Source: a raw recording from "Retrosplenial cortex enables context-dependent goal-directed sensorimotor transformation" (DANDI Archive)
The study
Thirsty head-fixed mice lick for water within 1 s of a 3 ms deflection of one whisker, rewarded in only one of two background noises (alternating every 20 trials); licking after a 10 ms tone is always rewarded. It asks how context changes cortical activity flow from sensation to movement.

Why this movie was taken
One of many sessions; this is a calcium-insensitive control. Awake mouse PB200, GFP (line inferred): changes reflect blood, movement or stray light, not calcium. Widefield through the skull, left dorsal cortex, one dF/F panel, black -2.3% to white +3.7%; single cells not resolved. Anterior right, lateral up, midline along the bottom; top right corner is outside the brain and can flicker. Approximate atlas positions (x from left, y from top, %): whisker S1 (36,42), tongue/jaw M1 (74,52), whisker M1/M2 (70,81), retrosplenial (43,90). 200 frames, 0-29.85 s, each averaging 15 raw frames (0.15 s); each pixel's 25th percentile subtracted; smoothed; no haemodynamic, motion or bleaching correction. Pixels 27.8 µm; enlarged 2x. Events: 2.9 s whisker, pink noise (unrewarded), no lick; 13.3 s tone, brown noise (whisker rewarded), lick ~13.7 s, water; 20.6 s whisker, lick ~21.3 s, water. Other movements unlisted.

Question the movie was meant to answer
Without a calcium indicator, does brightness change around stimuli, licks or at other times, and where?

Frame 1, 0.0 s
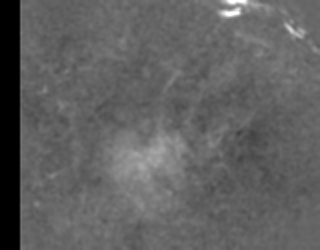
The dorsal cortex of an awake, thirsty mouse is seen here through the skull, from whisker and limb somatosensory areas to the motor areas that drive whisking and licking, with retrosplenial cortex along the midline. In the task, a whisker deflection should excite whisker S1, and background noise decides whether that activity should lead to licking. These cells carry GFP, which does not report calcium, so spikes cannot directly brighten it. Haemoglobin in the overlying vessels and capillaries absorbs both excitation and emitted light. When arterioles dilate and local blood volume rises, GFP usually dims; when blood volume falls, it brightens. The recording therefore tests how much vascular tone and movement alone can imitate cortical activity.

No listed stimulus has yet occurred, but the cortex is already uneven. A diffuse patch medial to whisker S1, probably in limb/trunk somatosensory and neighbouring parietal cortex, sits roughly 1% above its own low baseline, while tissue near tongue/jaw M1 is slightly darker. The patch's soft, regional spread suits locally lower blood volume, perhaps as vessels recover from an earlier dilation, though one frame cannot show this. Fine bright streaks probably follow surface vessels that have shifted or changed calibre. Whisker S1 itself does not stand out.

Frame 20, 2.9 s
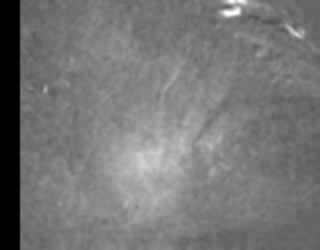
The cortex goes through a slow, spontaneous swing in brightness that starts before the whisker is touched. The limb/trunk-parietal patch fades until about 0.9 s, then recovers from about 1.5 s and climbs to roughly 2% above its low baseline by 2.9 s. The brightening also spreads laterally through whisker S1 and beyond, while frontal motor cortex changes less. GFP cannot report spikes, and a rise lasting more than a second suits vessels narrowing or emptying, so that less haemoglobin absorbs light. Spontaneous vasomotion or an arousal-related change in vascular tone could drive it, but the frames cannot separate these.

The whisker deflection falls at the end of this rise, so it cannot have caused it, and whisker S1 shows no separate focus yet. In the last 0.3 s retrosplenial cortex also brightens, by about 0.8%, as paired bright and dark lines sharpen along vessels and streaks return near the anterolateral edge. The same pairing appeared briefly at 0.2 s. The brain probably shifts slightly each time, perhaps as the mouse moves.

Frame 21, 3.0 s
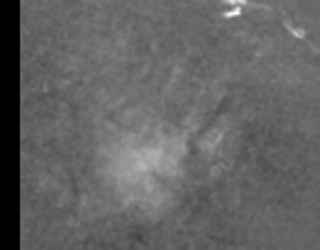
Cortex dims over most of the field within a single 0.15 s frame, by roughly half a percent, probably as the brain settles back from its small shift. The loss is strongest over retrosplenial cortex, about 1%, and runs through limb and tongue/jaw sensory cortex anterior to the limb/trunk-parietal patch, about 0.7-0.9%. The patch loses as much, but it started brighter, so its anterior and medial borders now stand out.

Whisker S1 dims less, by about 0.4%, and forms no focus of its own. In mice expressing a calcium indicator, a whisker deflection typically brightens S1 within tens of milliseconds, so its absence here is what GFP should give, although this is one trial.

Stimulus-evoked dilation usually takes about half a second or more to build, so this drop is probably too early to be that. The streaks near the anterolateral edge and along the vessel medial to them fade at the same moment, which favours a small brain movement reversing, perhaps with blood returning to midline vessels. A change in illumination is not excluded.

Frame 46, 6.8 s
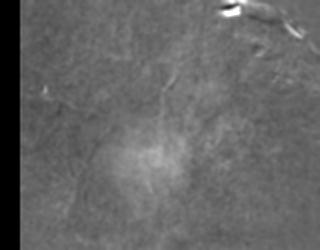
The cortex goes through another slow dimming and brightening, with no new listed event and no lick. By 3.5-3.6 s the dimming is strongest anterior to whisker S1, around tongue/jaw sensory cortex and the adjoining limb areas; the limb/trunk-parietal patch keeps a dimmer core. Brightness partly returns by 3.9 s, slips again by 4.2 s, then steps up at 5.1 s from the patch through S1 and, by 6.2 s, further anterolaterally. The likely cause is blood volume rising and then falling. A vessel-like line anterior to the patch stays dark while the tissue around it brightens, as expected if it still holds absorbing blood.

The trough comes about 0.6-0.9 s after the whisker deflection and the small brain shift, so it could include dilation linked to touch or movement, but it is broad and not centred on S1. Swings about 3 s apart are faster than typical 0.1 Hz vasomotion, so arousal or movement probably contributes.

At 6.6-6.8 s sharp lines appear along a lateral vessel and the anterolateral edge. Retrosplenial cortex brightens by about half a percent as lateral cortex dims, suggesting a brain shift, perhaps from an unlisted movement.

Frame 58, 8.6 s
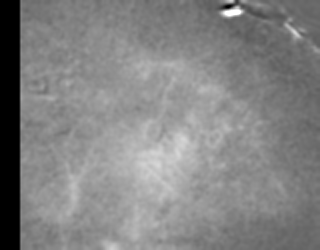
The cortex completes a third unprompted swing, with no stimulus or listed lick. It dims to a trough around 7.4-7.5 s, when most tissue sits near its own low baseline and the limb/trunk-parietal patch only about half a percent above. The dark vessel-like line along the patch's anterior border is clearest then, as expected if it is full of absorbing blood.

Brightening starts in the patch by 8.2 s, after the dark line has begun to fade, which falling blood volume could explain. By 8.6 s brightness has jumped to about 2% in the patch and about 1% across whisker S1 and medial frontal cortex, sparing the anterolateral margin. Retrosplenial cortex gains most, rising from baseline to about 1.7% within 0.3 s.

This last jump is unusually fast for vascular tone alone. A forked posterior vessel that runs toward the midline becomes bright with it, whereas sharp lines return only weakly at the anterolateral edge after a steady spell from 7.0 to 8.2 s. Movement probably contributes, by squeezing blood from medial vessels as well as by shifting the brain.

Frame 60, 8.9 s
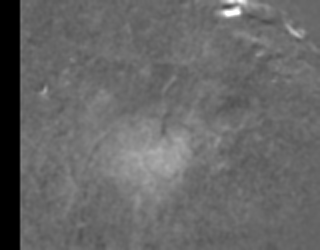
The cortex loses its sudden brightening almost as fast as it gained it, with no stimulus or listed lick. Retrosplenial cortex falls from about 1.7% to 0.3% in 0.3 s, and whisker S1, posterior cortex and medial frontal cortex return close to their own low baselines by 8.9 s. The limb/trunk-parietal patch falls from about 2% to just over 1% and so stands out again, with sharper borders.

The forked posterior vessel is still bright at 8.7 s and fades at 8.9 s, just when new streaks appear in anterolateral cortex. Its brightness therefore does not simply follow displacement. Medial veins refilling after a brief squeeze would suit it, with a further brain shift on top; an illumination change is not excluded.

A short dark vessel segment at the patch's lateral border stays dark throughout. It is not the line along the anterior border, which has not returned, so that line's earlier loss could still reflect falling blood volume. The patch's remaining brightness could also be a slower vascular component.

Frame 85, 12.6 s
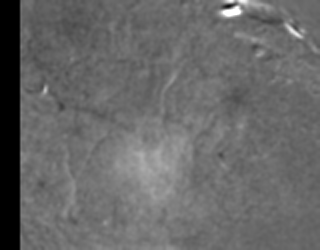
The cortex goes through a slower, regionally uneven swing, with no listed stimulus or lick. At 9.0-9.5 s tissue between whisker S1 and tongue/jaw M1, around tongue/jaw sensory cortex, dims to its low baseline while the limb/trunk-parietal patch holds about 1.2%. The dimming follows the fast brightening at 8.6 s by about half a second or more, so it may be a small local dilation after movement.

By 10.8-11.0 s the same territory brightens as an extension of the patch, while posterolateral cortex darkens slightly. Opposite changes in different regions argue against a uniform illumination change and suit local differences in blood volume. The extension fades through 11.4-12.0 s.

As it fades, a thin dark line emerges from posterolateral cortex to the patch's lateral border, clear by 12.0 s. The anterolateral edge looks steady from 9.4 to 12.0 s, so this is good evidence for a vessel dilating and absorbing more light, though a small shift is not excluded.

At 12.6 s sharp streaks return at that edge, and retrosplenial cortex and the forked posterior vessel brighten again. The brain has probably shifted, about 0.7 s before the tone, so the tone cannot be the cause.

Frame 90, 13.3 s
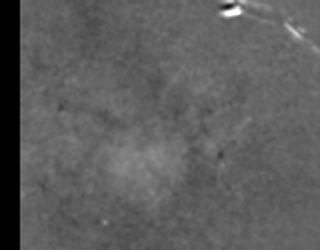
The cortex loses its brief brightening and then settles slowly, and the tone arrives without a visible response. Most of the loss comes in one 0.15 s step, by 12.8 s: retrosplenial cortex falls by about 1%, whisker S1, posterior and medial frontal cortex dim by about half that, and the forked posterior vessel vanishes. As at 3.0 s, this favours the brain moving back after a shift, with blood probably returning to medial vessels.

A slower phase follows. The limb/trunk-parietal patch regains a little brightness at 12.9 s, then fades to roughly half a percent above its low baseline by 13.3 s, and its sharp anterior border softens. The dark line at its lateral border also weakens. The patch's gradual fade suits rising local blood volume, but the line's fading does not by itself indicate dilation.

Tissue around S1 lightens slightly at 13.3 s, but the anterolateral edge sharpens too, so a small movement is likelier than a tone effect. Evoked dilation would usually come later, and the lick has not yet occurred.

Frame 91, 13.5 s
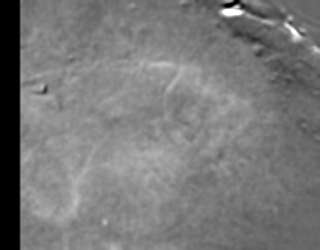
The brain shifts abruptly just after the tone and about 0.2 s before the listed lick, probably because the mouse has begun to move. Within one 0.15 s step, paired bright and dark edges appear around small structures in anterolateral and posterolateral cortex, as expected when fixed features are displaced. The forked posterior vessel and a branching vessel lateral to whisker S1 brighten at the same time.

Most of the cortex brightens together: retrosplenial cortex by about 1.3%, whisker S1, posterolateral cortex and the tissue between S1 and tongue/jaw M1 by roughly 0.8-1%, and medial frontal cortex by less than half a percent. Only the anterolateral margin dims. That opposite sign argues against a uniform illumination change, and evoked dilation would usually be slower and dim GFP.

Tongue and jaw movement probably starts before the lick is registered, but a postural or startle response to the tone is also possible. Neither S1 nor tongue/jaw M1 forms its own focus. In a calcium-indicator mouse, this movement signal could be mistaken for cortical activity preceding the lick.

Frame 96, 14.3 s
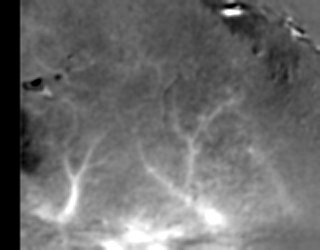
The cortex's surface veins probably lose blood as the mouse licks, while blood volume rises laterally. The forked posterior vessel brightens steadily from 13.5 s, through the listed lick, to a plateau at 14.1-14.3 s. A diagonal vessel and a branching one that meets it, near whisker M1/M2, emerge from 13.8 s. Their branches converge toward the midline, like veins draining to the sagittal sinus. They keep brightening while the paired edges of the brain shift weaken, so displacement cannot explain them. Less absorbing blood can, perhaps because brain movement or raised intracranial pressure squeezes them. In other mice, large draining veins lose haemoglobin at the onset of locomotion, before cortical blood volume rises (PMC11931294).

The midline strip over retrosplenial cortex climbs past 3.7%. Meanwhile whisker S1 and lateral cortex dim step by step over about 0.5 s, most around tongue/jaw sensory cortex, which falls from about 1.2% to slightly below its baseline. Such a graded loss so near the first tongue movements suits early arteriolar dilation, though movement adds to it. Tongue/jaw M1 shows no focus. In a calcium-indicator mouse, the medial brightening could pass for lick-related retrosplenial or M2 activity.

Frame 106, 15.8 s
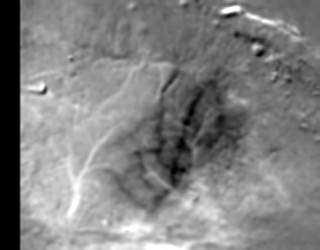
Arterioles are probably dilating in a strip from tongue/jaw sensory cortex through the limb areas between whisker S1 and whisker M1/M2. Darkening shows there as a faint smudge by 14.6 s, about 0.9 s after the lick, resolves into branches by 15.0 s and deepens sharply by 15.3 s. Wider arterioles hold more haemoglobin, which absorbs light, so GFP dims most along them and in the tissue between. The anterolateral edge is fairly steady from 15.0 to 15.6 s, so displacement alone cannot explain it. The dark branches run beside the bright converging vessels without replacing them, supporting my reading of the latter as veins.

The delay suits hyperaemia after the tone, lick or body movement, and the place suits sensory input from mouth and limbs; in other mice locomotion raises blood volume in limb sensory cortex (PMC6893036). Whisker S1 and posterior cortex instead brighten, S1 to about 1.7%, arguing against a uniform illumination change. The midline keeps about two thirds of its brightness at 15.2 s and recovers by 15.8 s.

At 15.8 s paired edges return abruptly, so another brain shift probably exaggerates the contrast. With a calcium indicator, the dimming could look like suppression and the S1 brightening like a late response.

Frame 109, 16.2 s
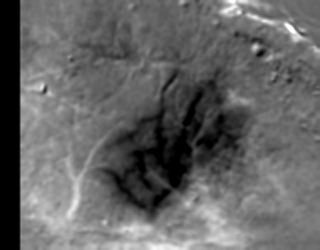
Arteriolar dilation probably strengthens and spreads backward through limb/trunk and neighbouring parietal cortex, about 2.5 s after the lick. From 15.8 to 16.1 s the dark branches lengthen posteriorly and toward the midline, two of them meeting there in a V. By 16.2 s, in one fast step, the branches drop below the -2.3% display floor and the tissue between them darkens too, bringing the limb/trunk-parietal patch to about -1.8% on average. That suits both arterioles and the fine vessels they feed holding more absorbing haemoglobin. The dimming also reaches the border of tongue/jaw M1.

Paired edges soften at 15.9 s while the branches stay dark, return by 16.1 s and ease slightly during the final step, so displacement matters less to this contrast than I suggested at 15.8 s.

The last step is not confined to the branches. Whisker S1 and retrosplenial cortex lose about 0.9% each, as much as the patch, and posterior cortex about 0.4%, so a wider blood-volume pulse or illumination change probably adds to the local loss. The converging veins stay brighter than their surroundings, so they have not yet refilled.

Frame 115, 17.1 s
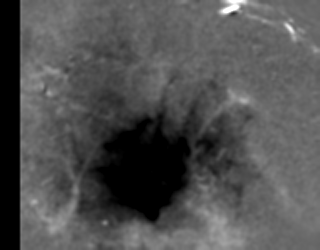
Blood volume probably keeps rising in limb/trunk and neighbouring parietal cortex, now through the tissue as well as along its arterioles. At 16.2 s dark branches enclosed paler tissue; by 17.1 s, about 3.4 s after the lick, the tissue between them has filled in as one patch below the display floor, hiding any further deepening. Branches first, then tissue, suits arteriolar dilation filling finer vessels, but dilation onsets vary and overlap between vessel types in mouse somatosensory cortex (PMC8270975), so large surface arterioles may simply show first.

The filling comes in steps, at 16.5 and 16.8 s with a partial reversal at 16.6 s, and paired edges sharpen and soften in parallel, probably because rhythmic movement modulates it. At 17.1 s those edges almost vanish while the patch is complete, so displacement cannot explain it.

The midline brightening ends meanwhile: retrosplenial cortex falls from about 1.6% to just below its low baseline, consistent with medial vessels refilling, although the forked vein keeps most of its contrast. Branches toward tongue/jaw M1 weaken, while whisker S1 sinks to about -1% beside the patch without forming its own focus.

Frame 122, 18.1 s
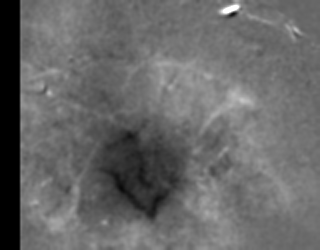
The hyperaemia in limb/trunk and neighbouring parietal cortex probably peaks and begins to recede. The patch stays below the display floor until about 17.5 s, nearly 4 s after the lick, with whisker S1 at about -1%. Recovery shows by 17.7 s. By 17.9 s the tissue has brightened enough to reveal dark vessels, including two meeting in a V toward the midline, and by 18.1 s they begin to fade too as the patch returns to about -1.3%.

The V retraces branches already dark at 16.2 s, so these are probably the same arterioles, still dilated. Arterial branches can reach this cortex from the midline, so convergence alone was weaker evidence for veins than I suggested at 14.3 s. The display floor hid vessels and tissue alike, so which began to recover first cannot be told.

Between S1 and tongue/jaw M1, where the darkening began, the dark branches vanish first and tissue rises to about 0.8%, probably as arterioles constrict. The anterolateral edge hardly changes during this recovery, so movement is an unlikely cause. S1 returns to its low baseline and forms no focus.

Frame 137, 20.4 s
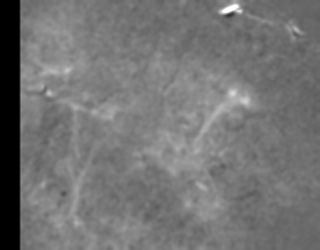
The hyperaemia in limb/trunk and neighbouring parietal cortex resolves, probably as arterioles constrict and the tissue returns to its resting blood volume. The patch recovers from about -1.3% to slightly above its low baseline by 20.4 s, roughly 6.7 s after the lick, a plausible time course for a vascular response. A broad brightening at 18.5-18.6 s, partly reversed by 18.9 s, reaches well beyond the patch while the anterolateral edge stays steady, so a wider blood-volume pulse or illumination change probably rides on the slower recovery.

The V-shaped vessels and the tissue around them pale together, each losing more than half of its darkness by 18.9 s, as expected if dilated arterioles and the bed they feed empty in step. The V is nearly gone by 19.6 s, while a diffuse medial remnant lasts until about 20.1 s. A thin dark line joining the patch's lateral tip at 19.2 s could be a feeding arteriole or a shift.

The curved vessel medial to tongue/jaw M1 brightens again from 19.6 s, perhaps because it has narrowed. The whisker stimulus is still 0.2 s away, so it will land on this recovering baseline.

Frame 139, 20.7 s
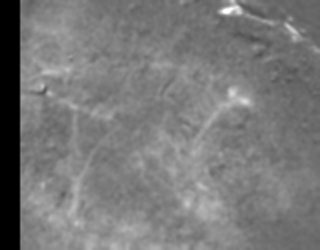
The brain shifts slightly just after the whisker deflection, probably because the mouse starts to move, and whisker S1 shows no response of its own. Cortex hardly changes up to 20.6 s. By 20.7 s, one 0.15 s step later, bright and dark lines sharpen along the anterolateral edge and around small structures just inside it, as expected when fixed features are displaced. The listed lick is still about 0.6 s away, so a whisking or startle reaction, or early preparation to lick, could be responsible. Similar shifts occurred without stimuli, so coincidence is possible.

Cortex along the midline brightens by about half a percent and that near whisker M1/M2 by about 0.3%, while S1 and the tissue anterior to it stay level. So regional a change argues against a uniform illumination change, and evoked dilation would usually come later. The medial pattern is a weaker version of that near the first lick, but here it precedes licking, so in a calcium-indicator mouse it could pass for early motor-cortex activity.

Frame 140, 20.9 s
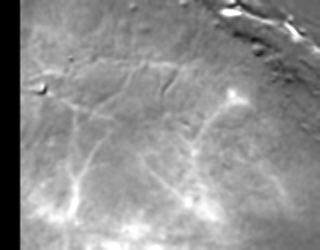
The brain is displaced further and its surface veins probably lose blood, about 0.3 s after the whisker deflection but still about 0.4 s before the listed lick. Within one 0.15 s step, the forked posterior vessel, the diagonal one near whisker M1/M2 and a fine network lateral to whisker S1 brighten. This is too fast for vasoconstriction but suits passive squeezing as the mouse braces or moves. Paired edges deepen along the anterolateral margin, which dims, so displacement contributes too.

Tissue over retrosplenial cortex and just posterior to whisker M1/M2 brightens locally by perhaps 1-2%. S1 brightens only modestly with its surroundings, without its own focus, and tongue/jaw M1 has none beyond the vessel beside it.

The pattern closely repeats that around the first lick, strengthening the link to movement, and nothing comparable followed the unlicked whisker trial. With a calcium indicator, it could pass for medial or motor activity linking touch to licking.

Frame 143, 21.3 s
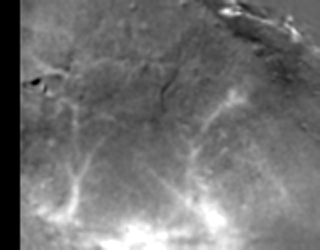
Arterioles around and anterior to whisker S1 are probably beginning to dilate, while the midline cortex stays bright from movement or squeezed veins. From 21.0 s, S1 and the surrounding tissue dim step by step, by roughly 1% in all. A vessel segment anterior to S1 darkens and extends medially as its bright companion edge fades, as expected if real absorption by blood is overtaking displacement. The anterolateral edge also softens by 21.3 s, although a posterolateral structure shifts at 21.1 s, so movement still contributes.

Dimming begins about 0.4 s after the whisker deflection and before the listed lick, so the lick cannot have started it. Touch or earlier movement could have, but S1 shows no separate focus, and similar dimming followed the tone.

Meanwhile, tissue over retrosplenial cortex and near whisker M1/M2 brightens past the 3.7% ceiling, while the fine network lateral to S1 fades. With a calcium indicator, this could look like medial activation with S1 suppression.

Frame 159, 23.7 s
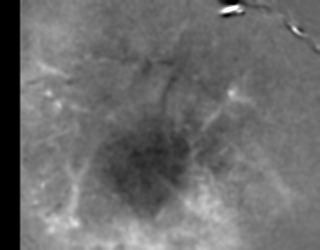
Blood volume probably rises again in limb/trunk and neighbouring parietal cortex, repeating the hyperaemia that followed the first lick. The dimming of whisker S1 reaches its trough at about 21.5 s and then reverses: S1 and posterolateral cortex brighten to about 1.8-2% at 22.4-22.6 s, as they did after the first lick. My reading of the S1 dimming at 21.3 s as early dilation therefore looks too confident for S1 itself. The strip anterior to it, through tongue/jaw sensory cortex, stays about 1% darker than the field as a whole from 21.6 to 22.8 s, so dilation probably did begin there.

The limb/trunk-parietal patch follows. Dark strips lie beside the bright vessel anterior to it at 22.5 s; the patch darkens from 22.8-22.9 s, shows a dark mesh at 23.3 s and fills in by 23.7 s to roughly -1%, about 2.4 s after the lick. The dilation thus again spreads from mouth and forelimb areas back toward hindlimb and trunk areas. The anterolateral edge is nearly steady from 22.5 s, so displacement cannot explain it.

The midline brightening holds until about 22.5 s, then fades. Recurrence after both licked trials favours licking, body movement or reward over touch alone. With a calcium indicator, this could resemble suppression after licking, with S1 activated beforehand.

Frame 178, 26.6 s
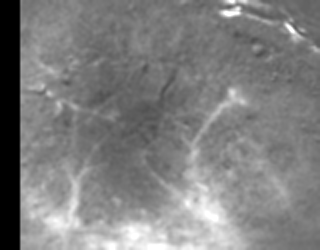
The hyperaemia in limb/trunk and neighbouring parietal cortex resolves, then the midline brightens and the veins probably empty again without a listed stimulus or lick. The patch holds near -1% until 24.1 s, about 2.8 s after the lick, loses about half its contrast with the rest of the cortex by 24.6 s and is only a faint shadow by 25.2 s. Arterioles have probably constricted. The anterolateral edge stays nearly steady as the patch clears, so displacement is not the cause, though a blood-volume pulse may hasten it. This response is weaker and shorter than the first.

Between 26.1 and 26.6 s, the forked and diagonal vessels and a thin one at the patch's medial border brighten, and tissue over retrosplenial cortex reaches the display ceiling. Whisker S1 and tissue medial to it dim slightly, while paired edges sharpen anterolaterally. An unlisted movement probably squeezes the veins and shifts the brain, so neither touch, tone nor reward is needed for this pattern.

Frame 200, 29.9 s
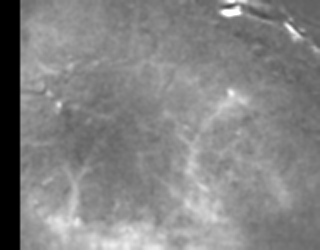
Blood volume probably rises once more in limb/trunk and neighbouring parietal cortex, this time with no listed stimulus or lick. The midline and veins fade by 27.0-27.2 s, then brighten again from 27.3 s to a peak at 27.6 s, so the mouse probably makes a second movement. The patch darkens diffusely, reaching nearly half a percent below its low baseline at 28.7 s, about 2 s after the first brightening. The dimming spreads posterolaterally by 29.3 s. The anterolateral edge stays steady from 28.2 to 29.3 s, so displacement cannot explain it. By 29.9 s the patch lightens medially, leaving a shadow posteromedial to whisker S1, while the midline brightens and the edge sharpens again.

This response is weaker than both earlier ones and lacks their dark branches, but it occupies the same place and follows a midline brightening in the same way. Neither licking nor reward therefore seems necessary: movement or arousal may suffice, though unlisted licks remain possible. Without a calcium indicator, cortex thus still shows fast medial brightening and slow parietal dimming, and S1 never forms its own focus.

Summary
GFP cannot report spikes, so this cortex shows mainly how blood, brain movement and possibly stray light alter brightness. From 0 to 12.6 s, limb/trunk-parietal cortex and its surroundings brighten and dim by about 1-2%, often without a listed event. Slow swings suit changing vascular tone; fast ones, as at 8.4-8.9 and 12.6-12.8 s, brighten the midline most and come with small brain shifts.

A stereotyped sequence appears around both licks. At 13.5-14.3 and 20.7-21.3 s, the brain shifts, and the forked vein and midline brighten, probably as bracing or movement squeezes out venous blood. Dimming then begins in a strip through tongue/jaw sensory and limb cortex, while whisker S1 and posterior cortex brighten to nearly 2% (15.0-15.8, 22.1-22.7 s). The dimming finally spreads back into limb/trunk-parietal cortex, along probable arterioles and through the tissue between them. It lasts from about 14.6 to 20 s after the first lick, deepest near 17 s, when S1 also falls to about -1%. After the second it is weaker and clears by about 25.2 s. Medial brightening from 26.1 s and faint parietal dimming near 28.7 s follow no listed event.

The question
Yes: brightness changes without a calcium indicator. The movie answers this clearly, but only partly says what triggers the changes. Around licks, retrosplenial cortex and cortex near whisker M1/M2 brighten within tenths of a second, past the 3.7% display ceiling (13.5-14.3, 20.7-21.3 s). Both times this begins before the listed lick. Tongue/jaw and limb sensory cortex then dim, followed by limb/trunk-parietal cortex, below -2.3% after the first lick (16.2-17.5 s). Medial brightening and parietal dimming also occur without a listed event (26.1-29.9 s), as do earlier swings. Whisker S1 joins broad changes but forms no focus after either deflection (3.0, 20.7 s). Three trials cannot separate stimulus, lick, reward, movement and context, but in another recording of this mouse the same sequence follows a whisker deflection with no lick response, which favours movement or arousal.

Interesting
1. The dimming starts near mouth and limb sensory cortex, then settles in the same limb/trunk-parietal territory. Licking, posture or limb movement may recruit blood there in turn; locomotion raises blood volume in limb sensory cortex (PMC6893036). The patch's early brightness (0.0, 8.9 s) may partly reflect this too, because the later dimming lowers its 25th-percentile baseline. I am fairly confident about blood, less about its trigger. Body video with haemoglobin-sensitive reflectance imaging would test both.

2. Midline tissue and veins brighten together around apparent movement (8.6, 13.7-14.3, 20.9, 26.6 s), and go on brightening as the displacement eases at 13.8-14.1 s. Movement may squeeze out venous blood, perhaps through raised intracranial pressure; draining veins lose haemoglobin early in locomotion (PMC11931294). I am moderately confident; focus changes could contribute. Pressure recordings with two-photon imaging of vein diameter would help.

3. Dark branches precede diffuse darkening (15.0-17.1 s), reappear as it clears (17.9 s) and run beside bright vessels, so arterioles may fill while neighbouring veins stay emptied. Confidence is moderate, because vessel identities are inferred and the display floor hides the peak. Arteriole labelling and measurements of diameter and flow could establish them.

